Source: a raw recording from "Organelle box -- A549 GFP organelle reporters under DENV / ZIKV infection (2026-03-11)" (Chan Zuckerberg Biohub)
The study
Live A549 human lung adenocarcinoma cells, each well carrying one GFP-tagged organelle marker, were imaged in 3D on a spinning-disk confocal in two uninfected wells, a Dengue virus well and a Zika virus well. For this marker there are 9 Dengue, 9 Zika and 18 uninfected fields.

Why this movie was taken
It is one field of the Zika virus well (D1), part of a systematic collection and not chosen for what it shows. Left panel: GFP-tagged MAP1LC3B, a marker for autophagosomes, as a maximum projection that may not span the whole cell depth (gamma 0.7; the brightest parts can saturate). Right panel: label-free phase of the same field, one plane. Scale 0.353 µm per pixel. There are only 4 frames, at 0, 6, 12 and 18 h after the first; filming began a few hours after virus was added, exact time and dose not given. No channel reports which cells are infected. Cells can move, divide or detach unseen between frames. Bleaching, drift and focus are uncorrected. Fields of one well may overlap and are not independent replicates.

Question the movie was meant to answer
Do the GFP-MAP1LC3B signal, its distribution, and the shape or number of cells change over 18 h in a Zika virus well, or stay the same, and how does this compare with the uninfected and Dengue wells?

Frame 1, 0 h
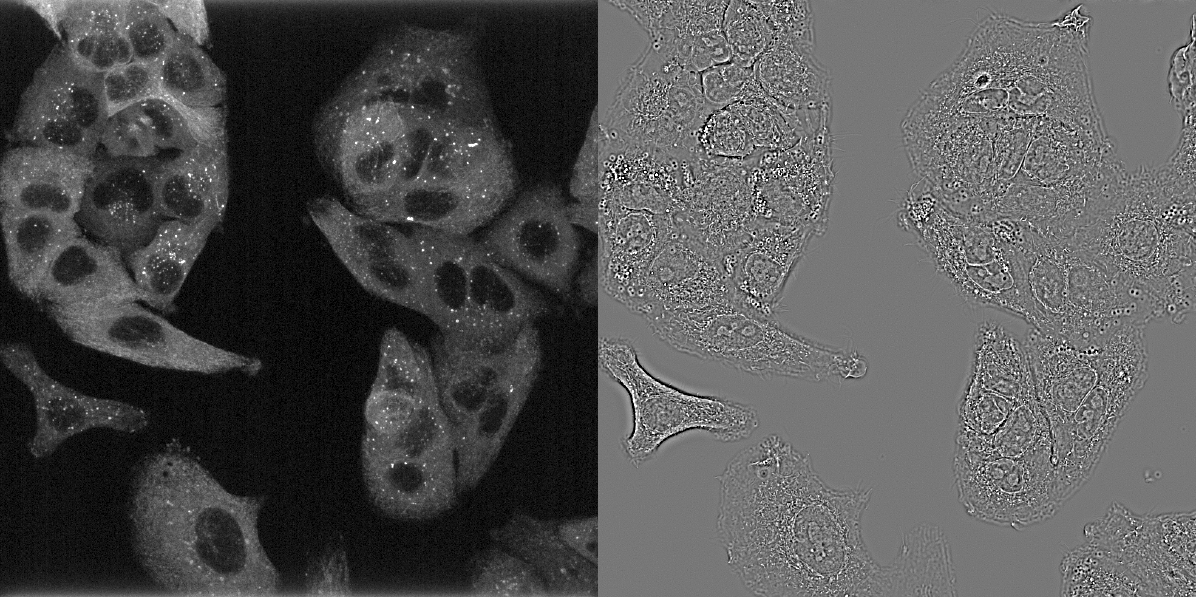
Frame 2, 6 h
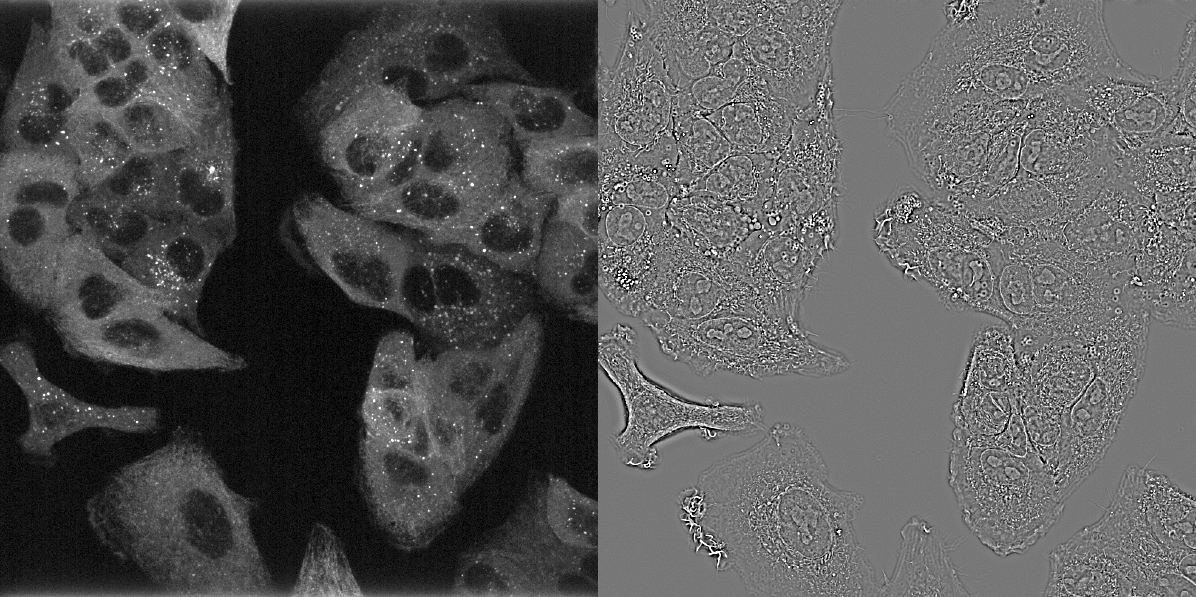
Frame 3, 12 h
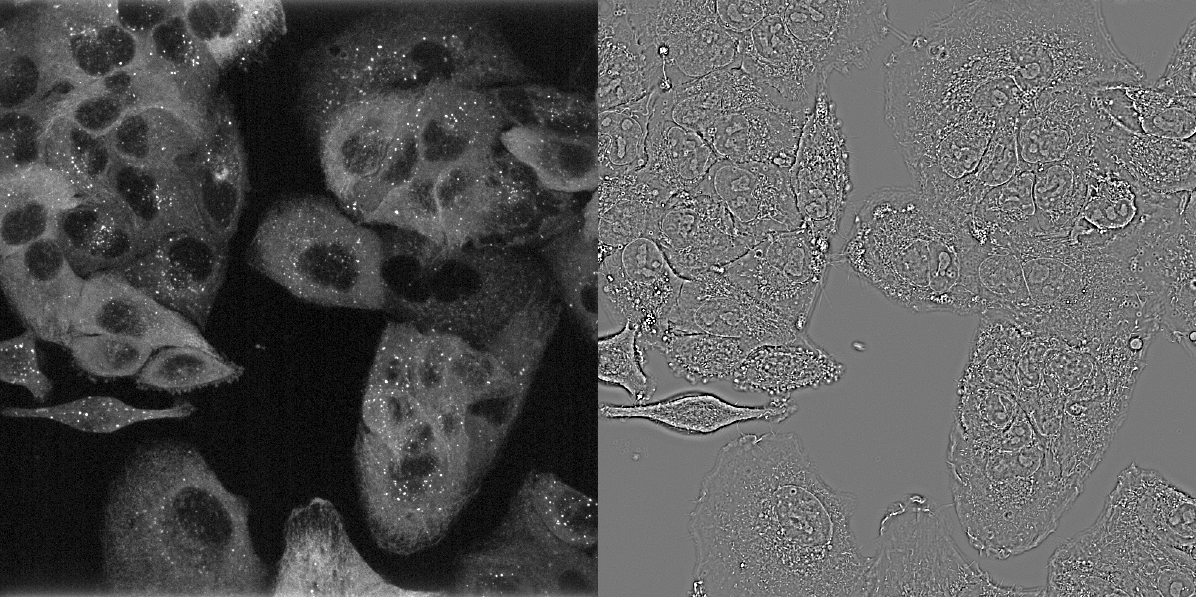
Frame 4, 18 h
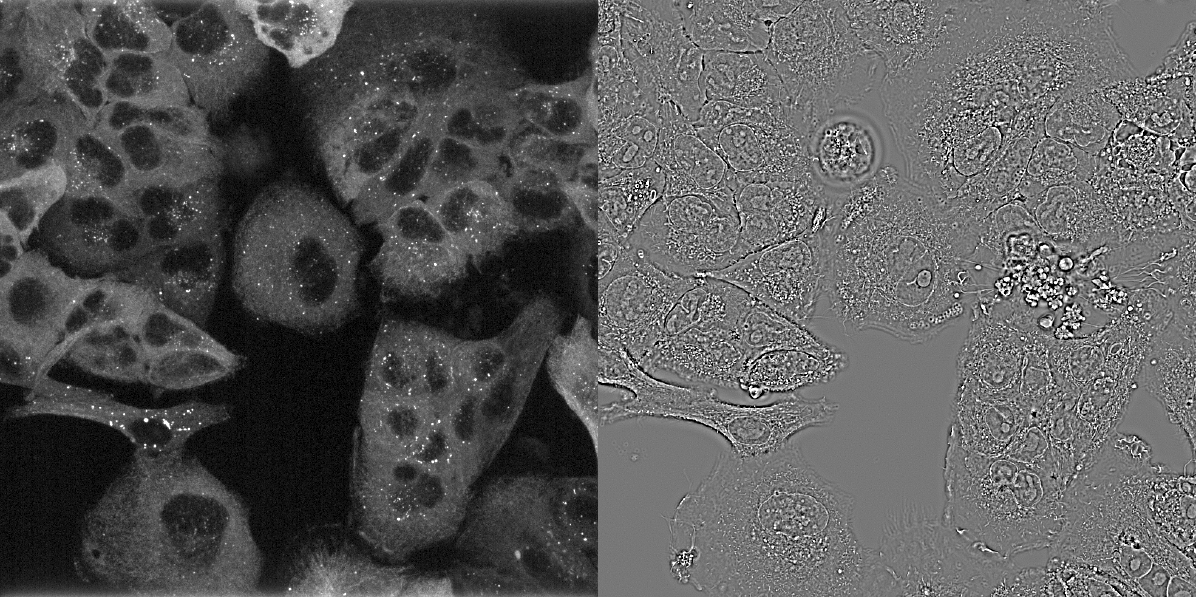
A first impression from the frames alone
Puncta rise, diffuse MAP1LC3B falls, then the cell probably dies. Seen: this cell's puncta rise about 1.7-fold at 6 h and are mostly lost by 12 h. Its diffuse signal falls to about two thirds and then about 40%. At 18 h blebs and vesicles fill its site with almost no MAP1LC3B, while touching neighbours keep their signal. Bleaching alone should have dimmed the neighbours too. Known: conjugation moves cytosolic MAP1LC3B onto membranes, and lysosomes degrade the inner pool. Inference: a burst of autophagosome formation may have been followed by consumption of the pool, perhaps with reduced synthesis, hours before the cell broke up. Thinning as the cell spread, slow leakage through a damaged membrane, or a focus change could give the same dimming. Infection is unmarked, so Zika cannot be assigned.

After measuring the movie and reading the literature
Cell loses autophagy marker, then apparently dies
One human lung cell in a Zika-treated well spread out, lost about half of its diffuse autophagy-marker brightness and many of its bright dots, and was apparently a heap of blebs by 18 hours, but only 1 of 3 deaths followed was preceded by dimming, so the dimming is not shown to lead to death.

The events are in the pixels, in one cell. A cell with two adjoining nuclei dims in diffuse MAP1LC3B from 125 to 86 to 60 over 0, 6 and 12 h. Its puncta go from 36 to 59 to 24, and by 18 h its site holds blebs and fibres with almost no GFP. Death is the natural reading, but it was neither filmed nor marked.

The tests a causal claim needs (volume dye, flux control, death and infection markers, full depth, denser frames) cannot be run on this record. The one prediction that could be checked, that dimming precedes death, held in 1 of 3 death events followed, and that one is the case which prompted the idea.

The first dimming is largely geometry: area grew 35% and integrated signal stayed level (+5 to +13% by outline). Puncta density rose only from 7.0 to 8.0 per 1,000 px, and an uninfected cell raised its puncta count 1.56-fold in one interval.

From 6 to 12 h the integrated signal fell 28-30% while area still grew. Over 0-12 h, three uninfected cells gained 1.45- to 1.71-fold. Bleaching and field-wide defocus do not account for the fall. A net loss of reporter is therefore likely, but not proven: puncta, nuclei and cytoplasm all fell to about 0.4-0.5, as they would if this cell left the projected slab. The projection could thus have produced part of the effect. Display gamma was undone; there is no averaging, but four frames hide everything within each 6 h gap.

Another field of the same well gives counter-examples, with limits. A spindle cell's median held (205, 229, 231) to the blebbed stage and then fell, yet its integrated signal had already dropped 63% at blebbing. A touching pair was undimmed at 6 h (121, 121) but at 83 in the blebbing frame. Neither showed a puncta rise. A binucleate cell fell from 90 to 54, lost 41% of its total and most puncta, and was intact at 18 h. In the main field two of five neighbour regions also dimmed and stayed in place, so neighbours did not all keep their signal. These hand-picked cells cannot give a rate, and deaths in the other four movies opened were not followed.

Zika cannot be assigned: infection is unmarked and whole-field puncta density shows no clear virus effect. Nearest known work opened is PMC9385206, where GFP-LC3B falls as lysosomes degrade it. What remains new is only the order of events in one cell. The record reports none of it.

Verdict: accurately seen, cause unresolved, proposed sequence weakly supported.

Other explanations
Likelihood as the main cause of the 6-12 h loss.
1. Reduced synthesis with ordinary turnover, from infection, stress or variable expression: about 45%. For: total falls while 3 of 3 uninfected cells followed accumulate reporter; a surviving cell in ZIKV_4 loses 41%. Against: no infection or translation marker.
2. Slab or focus loss in this one cell: about 25%. For: puncta, nuclei and cytoplasm all fall to about 0.4-0.5; the projection may not span the cell. Against: neighbours and whole-field punctum contrast are steady; phase texture unchanged (33, 31, 34).
3. Autophagosome burst consuming the pool (the reader's): about 10%. For: loss follows the puncta peak; lysosomes can degrade GFP-LC3 (PMC9385206). Against: puncta density rose 1.15-fold; an uninfected cell's count rose 1.56-fold (55 to 86) in 6 h; puncta held at most 11% of signal, though a snapshot does not measure flux; 0 of 2 other deaths had a prior puncta rise.
4. Slow leakage through a damaged membrane: about 8%. For: diffuse and nuclear signal fall together. Against: flat shape and clear nuclear outlines at 12 h; bright puncta also fall.
5. Outline or overlap error: about 10%. Against: the pattern survives 4 px changes.
6. Bleaching: about 2%. Against: most neighbours and the control cells gain signal.
Separate question, whether it died: debris drifted in and the cell left unseen, about 7%. Against: site vacated, fibres remain.

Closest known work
NEAREST OPENED: PMC9385206: GFP-LC3B level falls on starvation and mammalian lysosomes degrade GFP; puncta rise in the first 2 h and then stop increasing. Same: puncta rise and loss of GFP-LC3B. Differs: starved HeLa, no virus, no death. Left as new: only the order of events in one cell, without mechanism.
- PMC5977252 (opened): Zika in HUVEC raises LC3-II by 18 h, lowers p62 and shifts tandem LC3 toward red. Same: virus and LC3. Differs: endothelial cells, mock control; the passages read follow no single cell to death.
- PMC7349056 (opened): wild-type A549 confluency unaffected six days after low-dose Zika; RIG-I knockouts died, and infected cells showed shrinkage and blebbing. Same: cell line and virus. Differs: no LC3 in the passages read; dose here is unknown.
- PMC9640912 (not opened, abstract): live single-cell ER reporter in Dengue infection. Differs: not LC3.
- PMC6334974 (not opened, abstract): Dengue and Zika use LC3 by noncanonical routes. Differs: knockout genetics.

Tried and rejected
- Bleaching as sole cause: rejected, most neighbours and control cells gain signal.
- Field-wide defocus: rejected, punctum contrast steady. Local slab loss is NOT rejected.
- Spreading as the sole cause: sufficient for 0-6 h, not for 6-12 h.
- Nuclear area as a flattening test: failed; the 12 h areas fused or misassigned the two nuclei.
- Phase texture: 33, 31, 34, uninformative.
- A dim patch in ZIKV_4 (84, 50, 49, 40) not counted: identity uncertain.
- Whole-field puncta density shows no clear Zika effect: 3.6-7.2 per 1,000 px in three Zika fields, 3.8-6.2 in two uninfected, 5.3-6.0 in one Dengue field.
- One measuring script crashed and was rerun corrected.

